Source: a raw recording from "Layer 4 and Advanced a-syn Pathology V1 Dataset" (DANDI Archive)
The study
The authors injected alpha-synuclein preformed fibrils, which seed Lewy-like aggregates, into mouse primary visual cortex (V1) and imaged neuronal calcium in vivo, in layer 4 and at an advanced stage of pathology.

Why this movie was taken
It is one of many recordings made to follow V1 activity, here 12 months after injection in live Thy1-jRGECO1a mouse 1167. The file does not say whether this mouse got fibrils or was a control. Two-photon imaging of jRGECO1a, a red calcium indicator in excitatory neurons that brightens when they fire; it does not label aggregates. The run is labelled DG, read as drifting gratings; stimulus times are not stored. Left: fluorescence, fixed contrast. Right: same field, rise above each pixel's 30th percentile in this clip, 0% (black) to +36% (white); decreases appear black, fine speckle is noise and embossed edges are tissue motion. The clip is an arbitrary 59.6 s excerpt (raw frames 371-970 of 1500, recorded at 10 Hz), 150 frames about 0.4 s apart, each averaging 4 raw frames, rigidly aligned and smoothed in time and space, so brief events are blurred. Bleaching is not corrected. Spatial scale and depth are not given; orientation may be rotated or mirrored. It may be uneventful.

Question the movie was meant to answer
Does calcium fluorescence in this V1 field change during the visual stimulation run, and if so, where and when?

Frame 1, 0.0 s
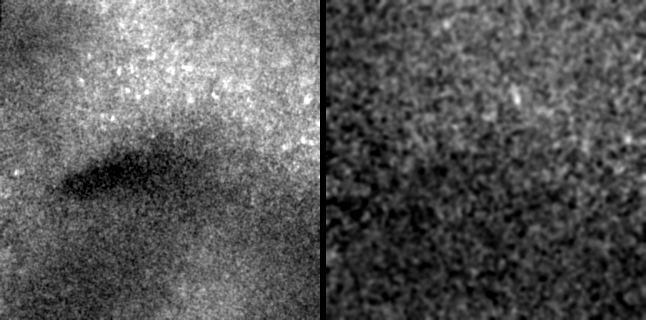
This is living mouse visual cortex, where jRGECO1a reports calcium in excitatory neurons. When such a neuron fires, voltage-gated channels admit calcium, the indicator binds it and brightens, then fades quickly as pumps clear the ion; in Thy1-jRGECO1a V1, grating responses fall by half in about 0.1 to 0.2 s (PMC6181368). In healthy V1, drifting gratings drive neurons tuned to their orientation and direction, while the surrounding mesh of dendrites and axons, the neuropil, reports pooled activity. The run asks whether such responses appear here, 12 months after injection; whether this animal carries fibril-seeded pathology is unknown.

The labelled tissue glows diffusely on one side of a dark, tapering band, probably the shadow of an overlying blood vessel absorbing light, and is dimmer beyond it. Few neurons show a clear soma outline. The small steady bright spots could be active processes, but jRGECO1a is known to collect in lysosomes as bright, unresponsive spots (PMC4846379), and aged neurons also hold autofluorescent lipofuscin.

No cell-wide flash is seen, but the network need not be silent: the dense neuropil stands about 14% above its clip baseline and the tissue beyond the shadow about 7%, part of which is fluorescence not yet bleached. One small elongated spot in the brighter neuropil stands out further, perhaps a process or part of a cell with raised calcium, though one frame cannot exclude noise or motion.

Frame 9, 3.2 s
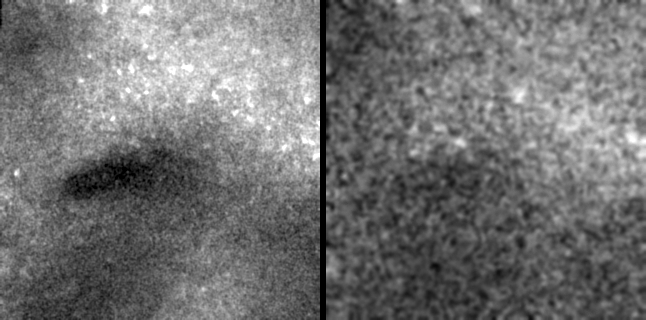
Small neuronal elements in the brighter neuropil are becoming active at staggered times, over a neuropil that rises in two steps. Calcium signal first lifts across the whole field between 0.4 and 1.6 s, by about 7% on both sides of the vessel shadow, and largely holds there until a second lift begins at 3.2 s. The site that stood out at 0.0 s fades, then brightens again by 1.6 s, peaks at 2.0 to 2.4 s and decays by 3.2 s, so it was probably a real structure rather than noise. A second spot near the tissue edge climbs from 0.4 s and stays high for over two seconds, and a third, at the vessel shadow's border, is up from 0.4 s and strongest at 2.4 to 2.8 s, which suggests repeated spikes sustaining their calcium. A broader patch is up from 1.2 to 2.0 s, and another appears as it fades. These could be small parts of dendrites, axons or somata.

The tissue shifted slightly around 1.2 s, and movement in depth can make steady bright spots flare, but their different time courses argue against motion alone.

At 3.2 s the neuropil on the edge-spot side lifts most, as pooled input to many processes would do. A grating may be driving it, but without stimulus times, spontaneous activity or a brain-state change fits equally well.

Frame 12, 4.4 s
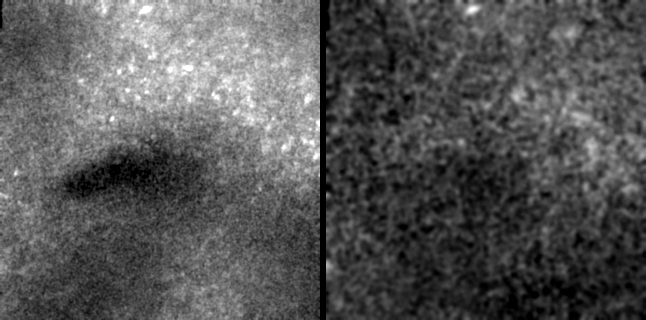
A brief, coordinated rise in calcium sweeps the whole of this V1 field and falls most of the way within about a second. The lift beginning at 3.2 s peaks at 3.6 s, adding roughly 8 to 12% of local fluorescence, most at the tissue edge but nearly as much beyond the vessel shadow, so many dendrites and axons were probably receiving or firing spikes together. Several compact elements brighten at the same time, including the first active site. Some remain raised at 4.0 s as the surrounding neuropil falls, then mostly fade by 4.4 s, consistent with larger local calcium loads taking longer to clear. One element at the far margin of the bright neuropil stays high through 4.4 s, perhaps because it kept firing.

Some spots have dark flanks, so slight tissue movement probably adds to their flare. Stray screen light should raise the dim tissue proportionally more, whereas this rise is close to a constant fraction of local fluorescence. A grating response, spontaneous burst or arousal change all remain possible.

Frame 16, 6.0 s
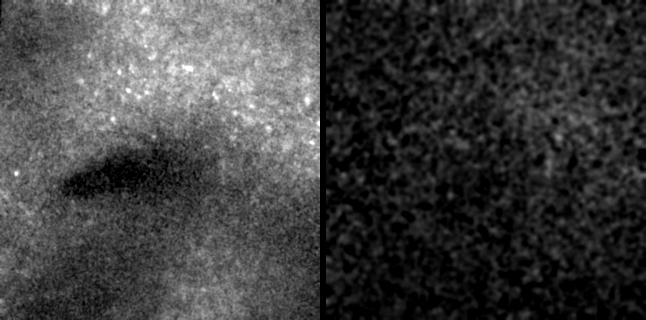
The V1 network is returning to quiet as calcium clears from its dendrites and axons. A diffuse elevation outlasts the burst on one side only: the brighter neuropil holds near +12% through 5.2 s while tissue beyond the vessel shadow is already down to about +3%; the tail then sinks at 5.6 s and is mostly gone by 6.0 s. jRGECO1a decay after one synchronous volley is too quick to explain a tail this long, so some low-level, unsynchronised firing probably continued in the dense neuropil.

The compact elements lose their contrast by about 5.2 s, merging into the neuropil level. The one at the far margin stays high through 4.8 s, dims at 5.2 s and disappears by 6.0 s, so its activity probably ended later than its neighbours'.

By 6.0 s some steady spots dim or leave dark pits while one beyond the bright neuropil looks sharper, so a small focal shift may contribute to the final drop. The decline alone cannot tell the end of a grating from the end of a spontaneous event.

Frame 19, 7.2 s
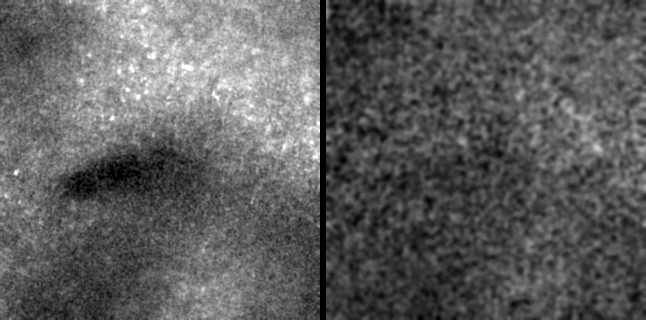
A second diffuse calcium rise is recruiting this V1 network after only a short lull. The neuropil lifts faintly at 6.4 s, more clearly by 6.8 s and most at 7.2 s, so many dendrites and axons are probably receiving or firing spikes again, with no peak seen yet. The brighter neuropil still has the higher level, but the rise itself is at least as large in the dimmer tissue beyond the vessel shadow, about 10% against 7%, so recruitment is field-wide rather than centred on the dense side. The shadow does not rise most, which argues against stray screen light as the whole cause.

Individual elements follow their own timing: one near the neuropil edge stays raised through 6.4 s and loses contrast by 6.8 s, while others, one faintly ring-like, emerge by 7.2 s. The ring could be a soma with indicator excluded from its nucleus, but it is close to noise size.

The steady bright spots keep their brightness as a group through this rise, so a focal shift probably adds little. Two rises could reflect successive gratings or spontaneous fluctuations; their spacing alone cannot tell.

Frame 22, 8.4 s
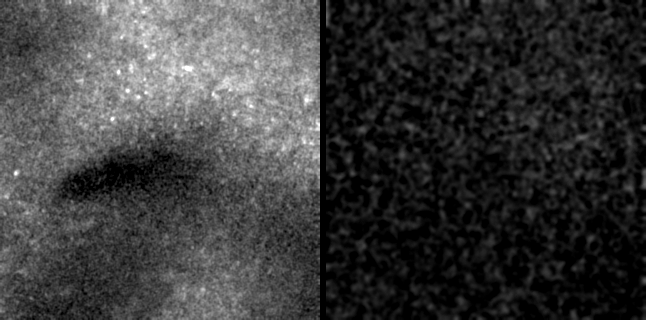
The second network-wide calcium rise crests and clears, leaving V1 quiet again. The neuropil holds its crest from 7.2 to 7.6 s on both sides of the vessel shadow, then falls by 8.0 s and is near its lull level almost everywhere by 8.4 s. Many dendrites and axons therefore probably stopped firing within a short window. This decline is faster than the first event's, with no lingering tail, which supports the idea that continued firing prolonged that one.

One compact element in the brighter neuropil, already raised at 7.2 s, peaks with the neuropil at 7.6 s, remains faintly visible at 8.0 s and is lost by 8.4 s, so a small active process or part of a soma is plausible. The possible ring weakens without becoming a clear soma.

The vessel shadow looks larger as the field dims, but its width relative to the flanking tissue hardly changes, so the fall needs no focal shift or vessel dilation. Peaks about 4 s apart could suit repeated gratings, but two events cannot establish a rhythm.

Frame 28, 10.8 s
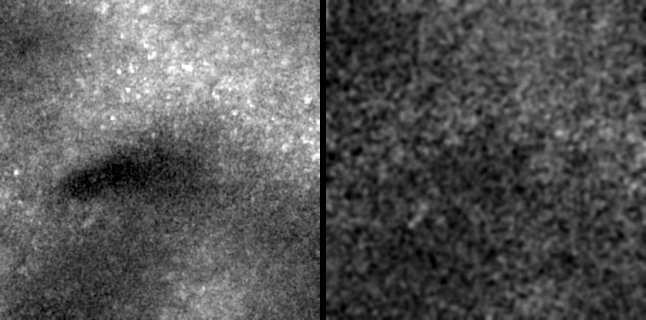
V1 is entering a third diffuse calcium rise, built gradually rather than in one volley. The network stays quiet through 8.8 s, the neuropil lifts patchily from 9.2 s, and it is highest at 10.8 s with no peak yet. A ramp this slow suggests that many dendrites and axons are being recruited progressively, or that their firing is increasing. Neither side clearly leads: the dense neuropil and the tissue beyond the vessel shadow both gain about 8%. The shadow gains a similar fraction, so its absolute rise is much smaller, again arguing against a uniform wash of stray light.

Small elements join at different times. One at the far margin brightens by 9.2 s, is elongated at 9.6 to 10.0 s, then loses contrast as its surroundings rise. Another in the bright neuropil emerges at 10.4 s and strengthens. Beyond the shadow, a short streak appears by 10.4 s and is clearer at 10.8 s, also faintly in raw fluorescence, so it is probably a dendrite or axon segment, although focus drift could reveal it.

Recurrence strengthens the case for repeated drive, but slow spontaneous or arousal-linked fluctuations still fit.

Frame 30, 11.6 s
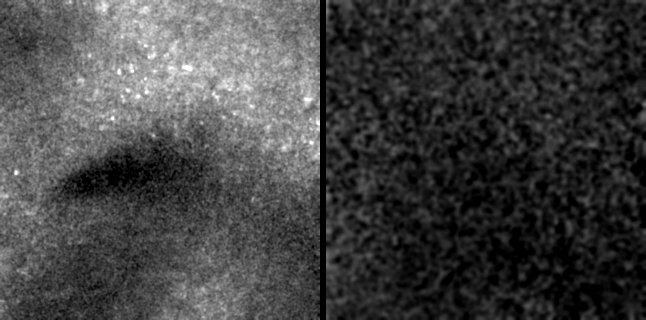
The third calcium rise crests and then collapses, so this V1 network ramps up slowly but switches off fast. The neuropil, raised since 9.2 s, holds near its 10.8 s level through 11.2 s, then falls across the whole field by 11.6 s, leaving a faint residue on the densely labelled side and around the shadow's tapered end. Many dendrites and axons probably stopped firing almost together.

The compact element that had strengthened in the bright neuropil fades by 11.2 s, as does the streak beyond the vessel shadow, so both end before the wider drop. An element at the far margin instead brightens at 11.2 s and remains weakly up at 11.6 s.

A field-wide fall this quick is within reach of the indicator, which halves in 0.1 to 0.2 s after gratings in this mouse line (PMC6181368). The steady spots and the shadow's width relative to its flanks hold through the drop, so focus or blood volume need not explain it. Three crests, at roughly 3.5 to 4 s intervals, make repeated gratings more plausible. Other runs labelled as gratings in this dataset, in two further mice as well as this one, show the same 4 s cycle and spontaneous runs do not, which favours stimulus drive over a slow intrinsic rhythm.

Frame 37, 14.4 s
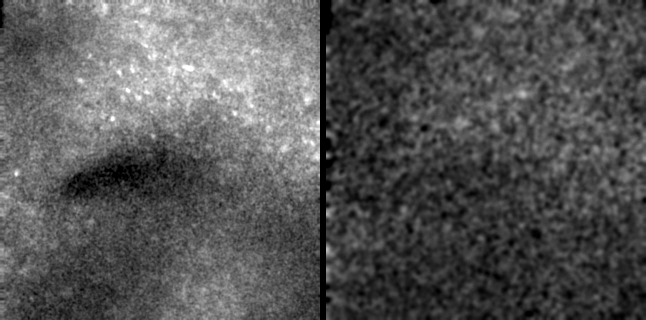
The V1 network falls silent, makes a small local rise, then enters a fourth broad calcium rise. Neuropil sinks to its lull level at 12.0 s, then lifts weakly by 12.8 s, mainly in the densely labelled tissue near the far margin, and is down again by 13.6 s. One compact element there is faintly raised from 11.6 s and brightens through 12.8 s, ahead of its surroundings, so a local group of processes was probably active without recruiting the wider network.

From 14.0 s the neuropil climbs quickly, reaching its highest level of this interval at 14.4 s, with a gain of about 7% on both sides of the vessel shadow and no peak yet seen. Another compact element in the bright neuropil stays raised in both frames, consistent with sustained local firing.

The tissue shifts slightly sideways at 14.4 s; this could mean the mouse moved, making arousal a possible contributor. The small rise at 12.8 s falls between the larger ones, so spontaneous or tuned local activity probably rides on the roughly 4 s cycle rather than replacing it.

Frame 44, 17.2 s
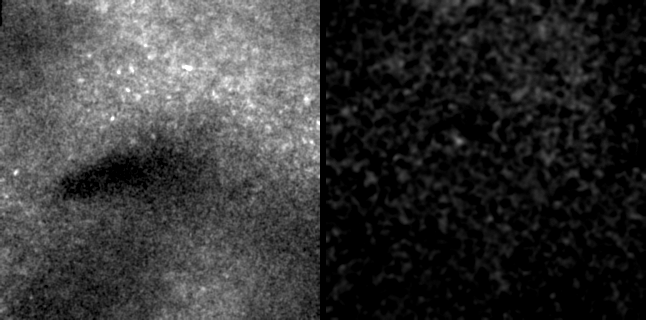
The fourth calcium rise is prolonged rather than a single volley, and it ends in another abrupt field-wide fall. After the 14.4 s crest, the tissue beyond the vessel shadow drops to near its lull level, while the densely labelled tissue toward the far margin dips at 14.8 s and climbs again to an equal or slightly higher level at 15.6 s. It stays raised through 16.4 s, weakens at 16.8 s and is near or below baseline almost everywhere at 17.2 s. Indicator decay from one burst would not last this long, so a local population of dendrites and axons probably kept firing after the rest fell quiet.

Compact elements light up late. Two near the far margin are up from about 15.2 to 16.8 s, at different times. One beside the vessel shadow, faint at 16.0 s, is strong at 16.4 and 16.8 s and still weakly up at 17.2 s. The bright-neuropil element active at 14.4 s fades, then returns by 16.4 s with an elongated neighbour. They are probably dendrite, axon or soma fragments with their own firing.

The shadow looks deeper after the fall chiefly because its surroundings dim. This longer, local second phase breaks the simple crest-and-lull pattern without ending the roughly 4 s cycle.

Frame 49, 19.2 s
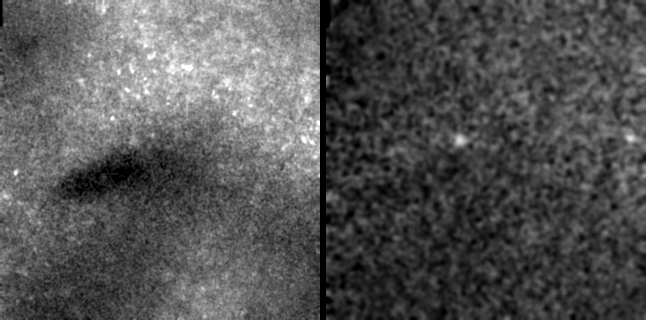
A fifth broad calcium rise is building in V1 after a short lull, again as a ramp rather than one volley. The network is quietest at 17.6 s, the neuropil lifts weakly from 18.0 s, first in the densely labelled tissue, and by 19.2 s it is up across the field, beyond the vessel shadow too, with no peak yet. Dendrites and axons are probably being recruited progressively.

The compact element beside the shadow leads: it fades at 17.6 s, reappears faintly at 18.0 s, is clear by 18.4 s and stays strong through 19.2 s. Its return at the place already bright in the first few seconds and at 16.4 s suggests a real process or soma fragment firing repeatedly. Another in the bright neuropil is up at 18.0 to 18.4 s, then merges into its surroundings. A far-margin spot flares at 19.2 s beside steady bright spots, so slight movement may contribute.

The shadow does not narrow relative to its flanks as the field brightens, so vessel calibre adds little to the rise. Its timing, about 4 s after the previous rise began, suits a repeating grating.

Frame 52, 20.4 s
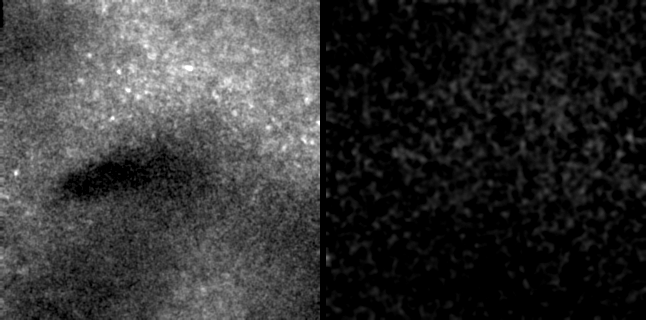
The fifth calcium rise crests and shuts off abruptly, as most earlier ones did. The neuropil is highest at 19.6 s, eases at 20.0 s and by 20.4 s is near or below baseline except for a weak residue in the densely labelled tissue, where some low-level firing or uncleared calcium may persist.

The compact element beside the vessel shadow, which had led the rise, is still strong at 19.6 s, weakens at 20.0 s and is nearly gone by 20.4 s, so it falls with the network rather than before it. A small elongated patch near it along the shadow's edge is up at 19.6 and 20.0 s, possibly a dendrite or axon segment. The far-margin spot peaks at 19.6 s with a short tail and fades by 20.4 s; its dark flank still suggests some movement.

The shadow looks broader only because the whole field dims; its width relative to the flanks changes by about 1%, and the steady spots hold their brightness. A near-synchronous drop in firing with fast indicator decay is therefore a sufficient explanation for this fall.

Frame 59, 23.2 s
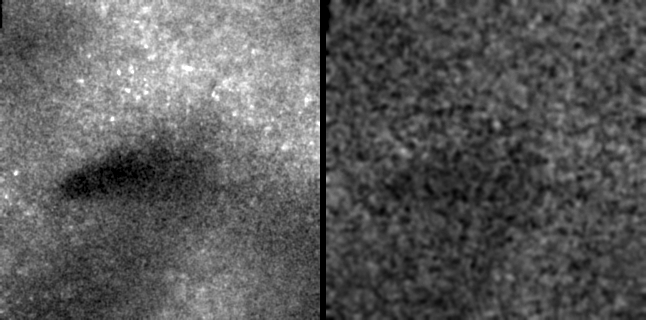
V1 passes through its deepest lull so far, then builds a sixth broad calcium rise in two steps. At 20.8 s the residue left in the dense neuropil has gone and nearly all tissue is at or below baseline, so little pooled firing remains. A weak, field-wide lift by 21.6 s stalls to 22.4 s, then fluorescence climbs quickly to its highest here at 23.2 s, with no peak yet seen. Dendrites and axons were probably recruited weakly at first, then much more strongly.

This time the densely labelled side does not lead: tissue beyond the vessel shadow is already the more raised at 22.4 to 22.8 s, and its total gain by 23.2 s, about 16%, exceeds the dense neuropil's 12%. Such wide spread fits a global drive such as a grating or arousal. The shadow narrows only slightly relative to its flanks. Its smaller rise, about 11% of a dimmer signal, still argues against stray light. One compact element near its edge, faint at 22.8 s, stands out at 23.2 s, possibly an active process.

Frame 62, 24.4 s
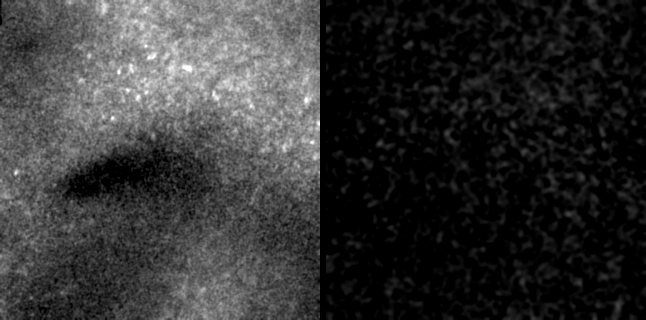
The sixth calcium rise crests and then shuts off across the whole V1 field within about 0.8 s. At 23.6 s the densely labelled neuropil gains a little more while the tissue beyond the vessel shadow has begun to fall, so the even spread at 23.2 s did not last. Fluorescence then drops steeply by 24.0 s and is near or below baseline almost everywhere at 24.4 s, leaving only a faint residue in the dense neuropil. Many dendrites and axons probably reduced their firing together. The compact element at the shadow's edge fades by 23.6 s, ahead of the network.

Focus is unlikely to drive this fall: the steady spots keep their brightness within noise while the neuropil around them loses about a tenth of its signal. A thin process, perhaps a dendrite or axon, becomes visible beyond the shadow without a matching calcium rise, probably because the neuropil glow that masked it has sunk.

This crest follows the last by about 4 s, keeping to the rhythm seen earlier, which suits repeated gratings better than irregular spontaneous bursts.

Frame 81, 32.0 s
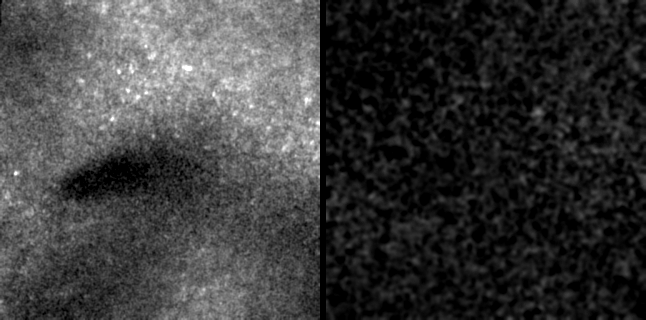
V1 falls to another deep lull, makes one broad calcium rise, then shows only weak, patchy activity. By 25.2 s even the residue in the dense neuropil has gone. Fluorescence climbs through 26.8 s to a crest at 27.2 s and is low again by 28.0 s, so many dendrites and axons were probably active briefly.

The rise is nearly even, about 7 to 9% in most tissue, though it begins on the shadow's tapered side at 26.0 to 26.4 s rather than in the dense neuropil. The vessel shadow is a little wider relative to its flanks near 25 s and narrower by 26.8 s, so vessel dilation or movement in depth may accompany the lull, but it stays narrow at 28.0 s when fluorescence has already fallen.

The later lift favours the shadow's tapered end at 29.6 s, reaches a small field-wide crest at 30.0 s, favours the opposite side at 30.8 s, ebbs at 31.6 s and is lifting again at 32.0 s. Local groups of processes could be taking turns, though a tilting focal plane could mimic this. One compact element stands out in the neuropil near the shadow from 31.6 to 32.0 s, possibly an active process. The 27.2 s crest keeps the roughly 4 s spacing; the weak, split activity near 30 to 32 s suggests a poor response to one cycle rather than loss of the drive.

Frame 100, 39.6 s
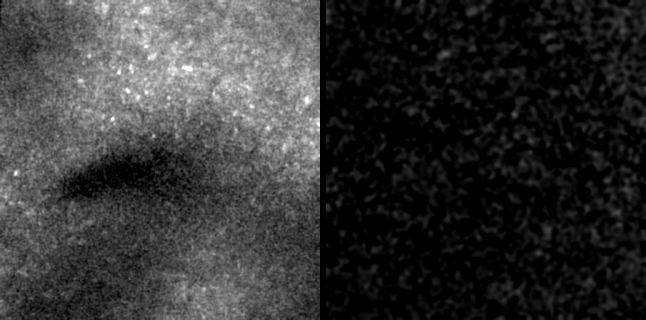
V1 makes a strong, field-wide calcium rise between two deep lulls, then a weaker one. The lift at 32.0 s runs on to a small crest at 32.4 s and drains away by 33.2 s, and by 34.0 s almost all tissue is below baseline. Calcium then returns quickly from 34.8 s, crests at 35.2 s with a gain of about 8 to 13%, the largest since 23 s, and is mostly gone by 36.0 s, so many dendrites and axons were probably recruited together. The tissue beyond the vessel shadow and around its tapered end leads, and the dense neuropil at the far side of the field lags.

After a lull at 36.8 to 37.2 s a second, slower rise crests at 39.2 s, gaining about 6% beyond the shadow and less in the dense neuropil, and is falling at 39.6 s. The edge spot seen in earlier rises is up again at 37.2 to 37.6 s, then lost, so it could be a briefly active process, though edge motion could mimic it. The compact element of 32.0 s fades after 32.4 s and does not return.

Crests at 35.2 and 39.2 s are 4 s apart and in step with the earlier cycle, which supports repeated stimulus drive. Their unequal size could reflect grating preference, adaptation or brain state; uncorrected bleaching lowers both against a clip-wide baseline.

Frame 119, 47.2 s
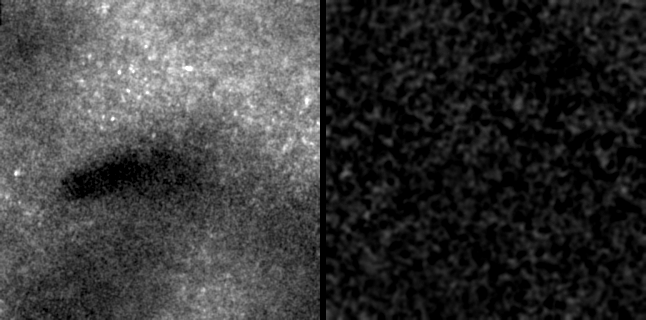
V1 makes two unequal calcium rises, drops into another deep lull, then makes a third. The dense neuropil is the quietest part at 40.4 to 40.8 s, yet leads the first rise, which crests at 41.6 s with a gain of about 8% there and 5% beyond the vessel shadow. A second, weaker lift at 42.8 to 43.2 s instead favours the tissue beyond the shadow, so different groups of dendrites and axons were probably recruited in turn. Nearly all of it is gone by 44.0 to 44.8 s. A faint lift around 45.2 s, mostly on the tapered side and beyond the shadow, fails, and the next field-wide rise crests at 46.8 s and is already easing at 47.2 s.

From 44.4 to 45.2 s a small spot beyond the shadow's tapered end is up against the silence, possibly one active process. Spots at the far edge at 42.0 and 44.8 s do not coincide, so tissue shift could explain them. At 47.2 s a compact element appears in the dense neuropil, unconfirmed so far.

The shadow is nearly a tenth wider relative to its flanks at 44.4 s than at 43.2 s, so vessel dilation or movement in depth may deepen this lull. The crests at 43.2 and 46.8 s fit the roughly 4 s cycle; the larger one at 41.6 s falls between, so not every rise is stimulus-timed. Rises this late show that bleaching has not hidden the fluctuations.

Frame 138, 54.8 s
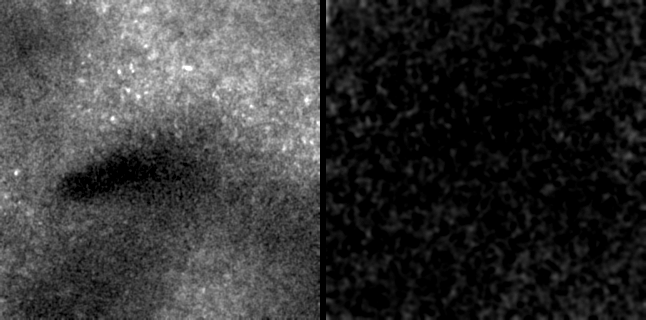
V1 drops into another lull, then produces its most prolonged calcium rise for some time and falls quiet again, so the network had not steadily run down. The weak lift at 47.2 s is gone by 48.4 s. At 49.2 s calcium returns first in the dense neuropil flanking the shadow on the side away from its tapered end. From 50.4 to 52.0 s it stays up as a plateau, as high beyond the shadow as in that leading flank and weaker in the rest of the dense neuropil, so dendrites and axons were probably recruited locally and then widely, with sustained firing. The plateau then collapses within 0.8 s.

Compact elements in that leading flank are up from about 49.6 s and one is still visible at 52.4 s, after most neuropil has fallen, which suggests processes or soma fragments with sustained firing or slower clearance. Two of these places also brightened in the burst near 4 s, so they are probably real structures that respond repeatedly. The 47.2 s element does not persist.

Silence is nearly complete from 52.8 to 53.6 s, and here the shadow truly widens relative to its flanks, by 10 to 15%, so vessel dilation or movement in depth may deepen this lull. A faint, patchy recovery follows at 54.8 s. The plateau spans the time expected for the next 4 s cycle, though it begins early.

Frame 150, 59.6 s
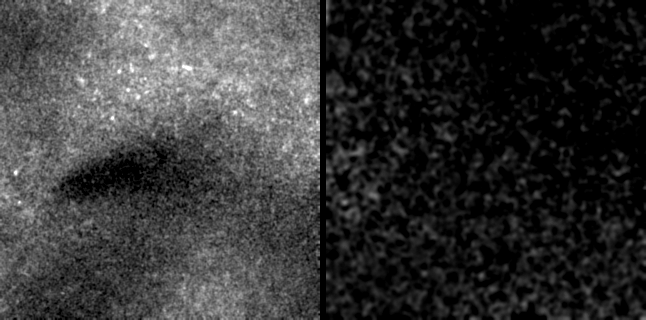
V1 completes one modest calcium rise, sinks into a sustained lull, then rises once more as the clip ends. The recovery at 54.8 s grows to a field-wide crest at 55.2 s, with a gain of 7 to 10% from the preceding lull on both sides of the vessel shadow, and then collapses: by 55.6 s only a weak lift remains, mostly toward the shadow's tapered end, and almost all tissue is below baseline from 56.4 to 58.4 s. Pooled firing was probably low throughout, though bleaching may deepen a lull this late.

Calcium returns by 58.8 s around the tapered end and beyond the shadow, crests at 59.2 s and is easing at 59.6 s. The gain is about 10% in those regions and 7% in much of the dense neuropil, so dendrites and axons were probably recruited unevenly. A tilting focal plane could mimic part of this gradient, although the steady spots hold their overall brightness. No compact element clearly persists.

Fluorescence in this field therefore changes repeatedly, mostly as diffuse neuropil rises. The last two crests, 4 s apart, keep the timing of most earlier ones, so repeated gratings are the likeliest pacemaker; arousal and intrinsic activity may still set the size of each rise, and no link to pathology can be drawn.

